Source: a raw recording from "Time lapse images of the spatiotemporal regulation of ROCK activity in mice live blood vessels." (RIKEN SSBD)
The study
Subcutaneous arterioles of living mice are imaged by two-photon microscopy before and after focal laser ablation, using FRET biosensors for ROCK, ERK or PKA or a smooth-muscle calcium sensor. Some mice receive fasudil, hexamethonium, atropine or PBS.

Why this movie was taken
It is one of several ROCK-sensor recordings under atropine (muscarinic blocker; dose unknown, presumably given beforehand), collected alongside other treatments and controls. Top: grey, total sensor fluorescence (structure, not activity). Bottom: FRET/CFP ratio relative to baseline, blue 0.8, green 1.05, red 1.3 (higher = more ROCK activity); dim where signal is weak, grey where a detector saturated. Channel identities are inferred. One optical plane, 145 x 36 µm, 0.284 µm/pixel; 37 frames, 5.01 s apart, 0-181 s. Frames 1-10 are baseline; 11-12 are black, and ablation is inferred to fall in this pause; imaging resumes at frame 13 (61 s). Saved target: 52% across, 71% down. The sensor is not specific to smooth muscle. Ratios are uncalibrated and unreliable in burned tissue and flowing blood; focus or position shifts are uncorrected and can change the ratio by several percent. Oblique streaks in the lumen are probably blood cells.

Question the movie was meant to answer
With atropine given, do the vessel's shape and the ROCK sensor ratio differ before and after ablation, and if so where and when?

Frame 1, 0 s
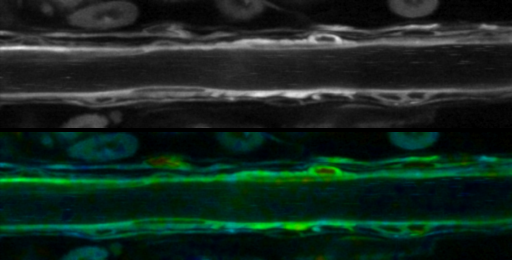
This is a small arteriole cut lengthwise, with two walls enclosing a lumen about 12 µm wide. In such vessels, endothelium lines the blood, smooth muscle wraps around it and sets the diameter, and connective tissue and nerves lie outside. The sensor is not specific to smooth muscle, so the thin wall layers cannot be assigned with certainty, and the rounded bodies outside the vessel remain unidentified.

Calcium drives smooth muscle contraction by activating myosin light chain kinase. RhoA-ROCK signalling sustains it by inhibiting myosin phosphatase, so ROCK can hold tone without a large calcium rise. The laser will injure the wall at the saved target, in the lower wall near mid-field. Atropine tests whether acetylcholine acting on muscarinic receptors is needed for the response. Those receptors can relax vessels through endothelial nitric oxide or contract muscle directly, so the outcome is not obvious beforehand.

For now the arteriole is intact and open: its walls run nearly parallel, with no local narrowing, and streaks in the lumen suggest flowing blood. ROCK activity in the wall sits near baseline, with modest patchiness. Two higher-ratio spots, in the upper wall and the tissue just outside it, precede injury and so cannot be responses to it.

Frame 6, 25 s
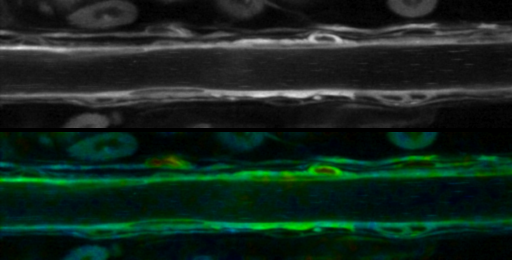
The arteriole holds a steady tone over these 25 s. Its two walls stay parallel and the lumen keeps its width of about 12 µm, with no constriction or slow vasomotion. Moving streaks persist in the lumen, so blood is probably still flowing. Smooth muscle force therefore appears to balance blood pressure, although this movie cannot show how much of that force depends on ROCK.

ROCK activity in the wall shows no sustained rise or spreading wave. The same patches stay slightly higher, including the stretch of lower wall around the future target, and their small flickers reverse between frames, as slight tissue movement or focus change could produce. In the ring-shaped profile in the upper wall, the highest ratio lies in the dim core, possibly a nucleus with little sensor. It may reflect weak signal or autofluorescence rather than strong ROCK activity. This stability makes a useful reference for the injury, but without an untreated comparison it does not reveal what atropine does to resting tone.

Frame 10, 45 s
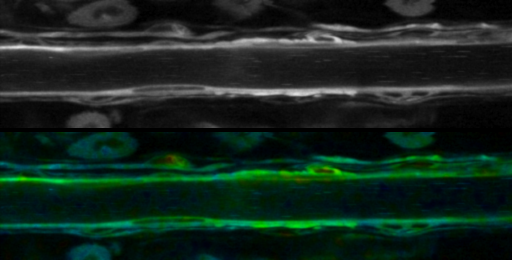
The arteriole reaches the end of its baseline with tone unchanged. The lumen is still about 12 µm wide along its length, the walls remain parallel, and blood streaks persist, so smooth muscle has neither constricted nor relaxed measurably in the last 20 s.

ROCK activity also shows no sustained trend. The lower wall around the future target remains slightly higher than its neighbours, brightening and fading in short patches. The inner edge of the upper wall, near the ring-shaped profile, shows a faint higher-ratio rim that was already there at 25 s. It could lie in endothelium or inner muscle, or come from imperfect channel overlap at the wall edge.

By 45 s the ring has flattened and small projections on the outer lower wall have faded, while the lumen keeps its width. The tissue has probably shifted slightly through the optical plane rather than the cells contracting. Later differences of this size should therefore not be read as injury responses.

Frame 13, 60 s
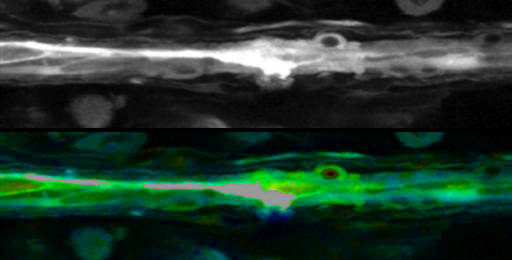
The arteriole has constricted hard after the inferred ablation. Its walls have come together and the open lumen has disappeared along the whole 145 µm field, so the response reaches far beyond the burn. The wall tissue looks thicker, and the ring-shaped profile in the upper wall is rounder, as expected if circumferential smooth muscle shortened and bunched up. The rounded bodies outside stay nearly in place, so a focus shift alone is unlikely, although a grazing cut could exaggerate the closure.

At the target, a very bright mass bulges outward through the lower wall, probably burned tissue, perhaps with platelets. A bright axial band runs to one side. It is probably the collapsed inner lining, because plasma was dark in the open lumen and should not glow when trapped. Tapered dimmer pockets between its folds, at the far end, could be slivers of lumen or endothelial nuclei. Saturation hides ROCK activity in much of the mass and band.

ROCK ratio is modestly higher beside the burn, but near baseline or lower along much of the constricted wall. Early closure could therefore be calcium-driven, though the pause hides its onset. Atropine, if effective, did not prevent it, arguing against an absolute need for muscarinic signalling.

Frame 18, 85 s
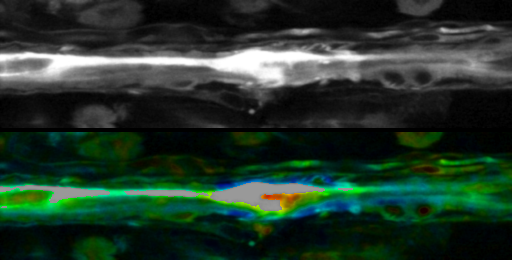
The arteriole stays constricted for another 25 s, with no open lumen or streaming blood returning, so smooth muscle is probably maintaining its force. In the lower wall, a pair of profiles with dim centres, thin and flattened before injury, is now clearly rounder: each centre keeps its length of about 4.5-5 µm but is roughly 3-4 µm deep instead of 1.5-2. They are probably circumferential muscle cells bunched up by contraction. The upper ring fades as the plane shifts, so depth may contribute. The dark pocket in the bright axial band, at the end away from the upper ring, was present at 60 s and is too ambiguous to count as reopening.

Beside the burn, a high-ratio pocket strengthens from 65 s, while the flanking wall falls below baseline from about 70 s. ROCK could be rising locally, but the pocket abuts saturated, damaged tissue. Farther along, the wall shows no spreading increase. The bodies outside, on both sides of the vessel, rise together by about 10% between 60 and 80 s at unchanged brightness. That is hard to explain by focus; a tissue-wide ROCK response is possible, as is a chemical or optical effect on the sensor.

The burned mass now extends along the upper wall as its outward bulge fades, perhaps a growing plug or tissue entering the plane.

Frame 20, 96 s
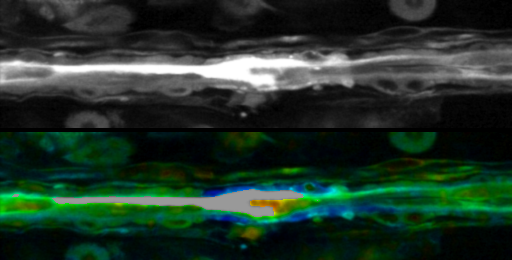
The arteriole remains constricted, with no wide lumen or streaming blood restored, so smooth muscle is probably still holding force. On the side with the paired ring profiles, darker slits now separate wall layers. They could be a thin residual lumen, but the whole tissue has shifted by about 2 µm and new structures have come into the plane, so this is not clear relaxation.

The shift helps identify cells: more rings with dim centres line the outer lower wall. They are probably circumferential smooth muscle cells cut across, with nuclei that exclude sensor. Two bodies outside also show dim centres, fitting nucleated cells, perhaps mast cells or macrophages.

ROCK ratio in that slit-bearing segment returns from below toward baseline, while the nearby outside body falls. The change is therefore not a uniform optical offset, though depth could explain it. The pocket beside the burn weakens slightly, making a continuing local rise less convincing; its flanks stay low. No ROCK wave spreads outward.

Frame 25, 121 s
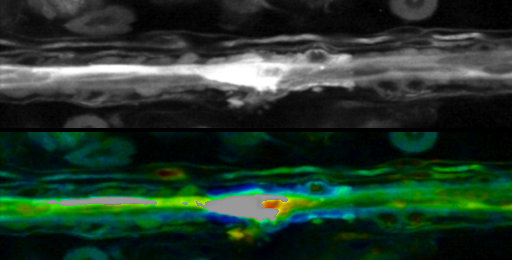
The arteriole stays closed for another 25 s, so smooth muscle is probably still holding force. The slits on the side with the paired rings fill in rather than widen, and the pocket at the far end of the axial band loses contrast without growing. Neither supports reopening, although wall layers keep moving through the plane.

ROCK ratio on the paired-ring side, away from the burn, has climbed since 85 s by about 5-7%, from at or slightly below its pre-injury level to 2-6% above it. This wall is not saturated, and the bodies outside fall over the same period, back to their pre-injury ratio by about 106 s, so a uniform optical offset cannot explain both. Slowly rising ROCK would fit muscle sustaining closure, but the change is small enough for a different plane to contribute. The end far from the burn rises first, so the rise does not spread out from the injury.

On the other side the axial band dims most clearly between 111 and 116 s, uncovering a ratio modestly above baseline, while the outer wall stays near or below it. Detectors near saturation distort the ratio there, so its appearance does not date a ROCK rise. The pocket beside the burn is again strongly elevated, and its flanks remain low. Bright fragments collect outside the lower wall, probably injury debris or platelets.

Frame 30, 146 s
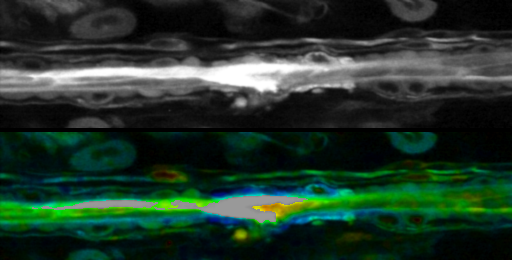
The arteriole remains closed for another 25 s: no wide lumen or streaming blood returns, so smooth muscle is probably still holding force. Rounded bulges become clearer along the outer wall on the side away from the paired rings, beside a ring with a dim centre. They fit shortened circumferential muscle cells seen end-on, but a body outside also reveals a dim centre as the plane shifts, so they need not be newly contracted. The blunt-ended pocket in the axial band sharpens without widening, perhaps a collapsed lumen between folds of inner lining.

The axial band dims until about 131 s, then saturates again by 141 s. Its earlier dimming was therefore reversible, and no lasting ROCK change can be inferred there. The pocket beside the burn stays elevated with low flanks, its visible area changing with saturation. No ROCK wave spreads outward. Fragments below the injury give way to one compact body, perhaps clumped debris or platelets, whose high ratio cannot be read as ROCK activity.

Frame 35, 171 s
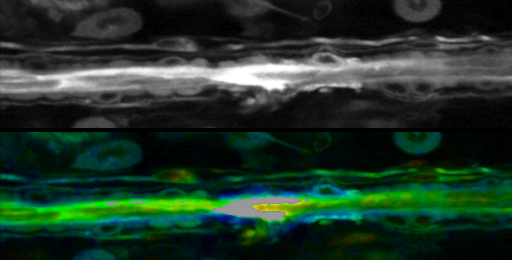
The arteriole stays closed for another 25 s, so its smooth muscle is probably still holding force. The blunt-ended pocket at the far end of the axial band keeps its length and its width of about 4 µm once tissue drift is allowed for. Its inside is still far brighter than the open lumen was, and no blood streams through it. It could be a collapsed lumen between folds of inner lining, but it gives no sign of relaxation yet. Scalloped bulges persist along the outer lower wall, fitting bunched muscle cells; their brief slant at 161-166 s is probably movement during scanning.

The axial band dims again, uncovering a ratio modestly above baseline, as at 116 s. This recurrence makes elevated inner-wall ROCK somewhat more plausible, but near-saturation remains an alternative. On the paired-ring side, where the wall is not saturated, the ratio also stays modestly above its pre-injury level. The pocket beside the burn eases from strongly to moderately elevated as its visible area changes, while its flanks stay low; no wave spreads outward.

The compact body below the injury breaks up into fragments, or moves out of plane, making a stable platelet clump less likely.

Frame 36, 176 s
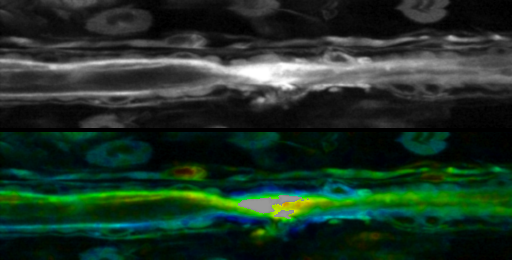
The arteriole now reopens on one side of the burn: within 5 s, the segment away from the paired rings gains a dark lumen about 7-8 µm wide, tapering to closure at the injury. The opposite side stays shut. The bodies outside shift by 2-3 µm, so depth contributes, but the bright axial core separates into two wall lines while the scalloped muscle profiles and a ring in the lower wall flatten. That fits real distension. The opening is abrupt, since the pocket in the band had neither widened nor darkened before it. The axial band loses its saturation as the walls part, as expected if it was collapsed lining stacked on itself.

Blood pressure probably overcame weakening muscle force and pushed the folded lining apart up to a closed or plugged injury site. No clear streaks show whether flow has resumed.

ROCK ratio in the reopened segment stays near or modestly above baseline along the upper inner wall and low along the lower wall. Reopening therefore has no evident uniform ROCK fall, though these layers have moved.

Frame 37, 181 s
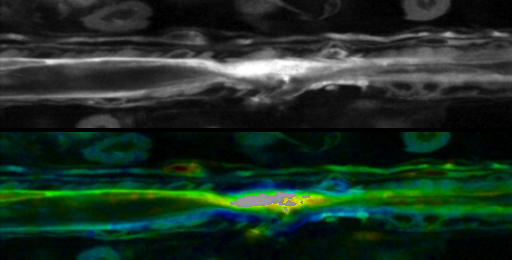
The arteriole keeps reopening on the side away from the paired rings. Its lumen widens from about 7-8 to roughly 9 µm, nearing the 12 µm baseline, and still tapers shut at the burn. The two walls move apart while the neighbouring muscle profiles stay flattened, which supports distension as muscle force falls. Outside bodies again change shape and position, so depth and motion contribute. No clear streaks show restored flow.

On the paired-ring side, a narrow wedge 2-3 µm wide now separates the wall layers at the end farthest from the burn, as dark as the lumen on the reopened side. Reopening may be starting there too, but it shows in one frame at the field edge. Nearer the burn that side stays closed, and its paired muscle profiles remain rounded.

ROCK ratio still shows no uniform fall: the upper inner wall stays modestly above baseline and the lower wall low. The pocket beside the burn remains elevated, next to saturated tissue.

With atropine given, this vessel therefore constricted along the whole field after injury and began relaxing on one side about two minutes later, without a clear spreading ROCK wave. One vessel cannot show what atropine itself changed.

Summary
Arteriolar smooth muscle sets vessel diameter. In other work, calcium starts contraction, and ROCK sustains it by inhibiting myosin phosphatase (PMC12650322). From 0 to 45 s the arteriole held steady tone, with parallel walls, a lumen about 12 µm wide and no sustained ROCK trend. By 60 s, after the inferred ablation, its walls had come together along the whole field. A saturated mass of probably burned tissue bulged at the target, and the muscle layer looked thicker; muscle profiles flattened before injury became rounder. The vessel stayed closed to 171 s. The ROCK ratio was high in a pocket beside the burn and low in the adjacent flanks. Away from the burn it was at first near or below baseline, then rose by about 5-7% on the paired-ring side between 85 and 121 s and stayed modestly raised. Cells outside the vessel showed a brief rise of about 10%, gone by about 106 s. At 176-181 s one side reopened abruptly to about 9 µm, tapering shut at the injury, as its muscle profiles flattened. Blood pressure probably distended weakening muscle there. At 181 s a narrow dark wedge also appeared at the far end of the other side. Restored flow was not seen.

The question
Partly answered. Shape clearly differs: the vessel is open through 45 s, closed along the field from 60 to 171 s, and reopened on one side at 176-181 s. Depth shifts may exaggerate the closure. The ratio differs less securely. It is raised beside the burn, strongly from about 70 s, low in the flanking wall from about 70 s to the end, and modestly raised in the wall farther away from about 110 s. Saturation, damage and focus shifts limit these readings, and no wave spreads from the burn. In the dataset's PBS recording a vessel also closes and then partly reopens on one side, so closure and partial reopening are not peculiar to atropine. With single vessels of different size, any smaller effect of atropine cannot be judged; if it was effective, muscarinic signalling was not essential for constriction.

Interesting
1. The arteriole closed up to about 70 µm from the burn within the 15 s gap, without a visible ROCK wave. Depolarisation through gap junctions, nerve activity or pressure loss could explain this. Confidence is high for the wide closure, low for mechanism. Faster calcium imaging with gap-junction or adrenergic blockers would test it.

2. One side reopened first, within 5 s, ending at the injury. Two other atropine recordings (7c and 11f) and the PBS recording also open first on one side of the burn. It may be the upstream, pressurised side, with a plug or persistent spasm beyond it. Confidence is moderate for asymmetry and low for cause. Dye-labelled plasma, platelet labelling and z-stacks would show flow direction, plug and true diameter.

3. Wall and surrounding cells changed in opposite directions: the bodies outside rose and fell back by about 106 s at steady brightness, while the constricted wall rose later and stayed up. Similar outside rises, some longer, occur in the PBS and other atropine recordings. They could be tissue-wide ROCK activity or a chemical effect of injury and lost flow on the sensor; the late wall rise could be ROCK holding the contraction. Confidence is moderate for the timing, low for ROCK as cause. A ROCK-insensitive control sensor, cell-specific sensors, lower detector gain and fasudil would test it.

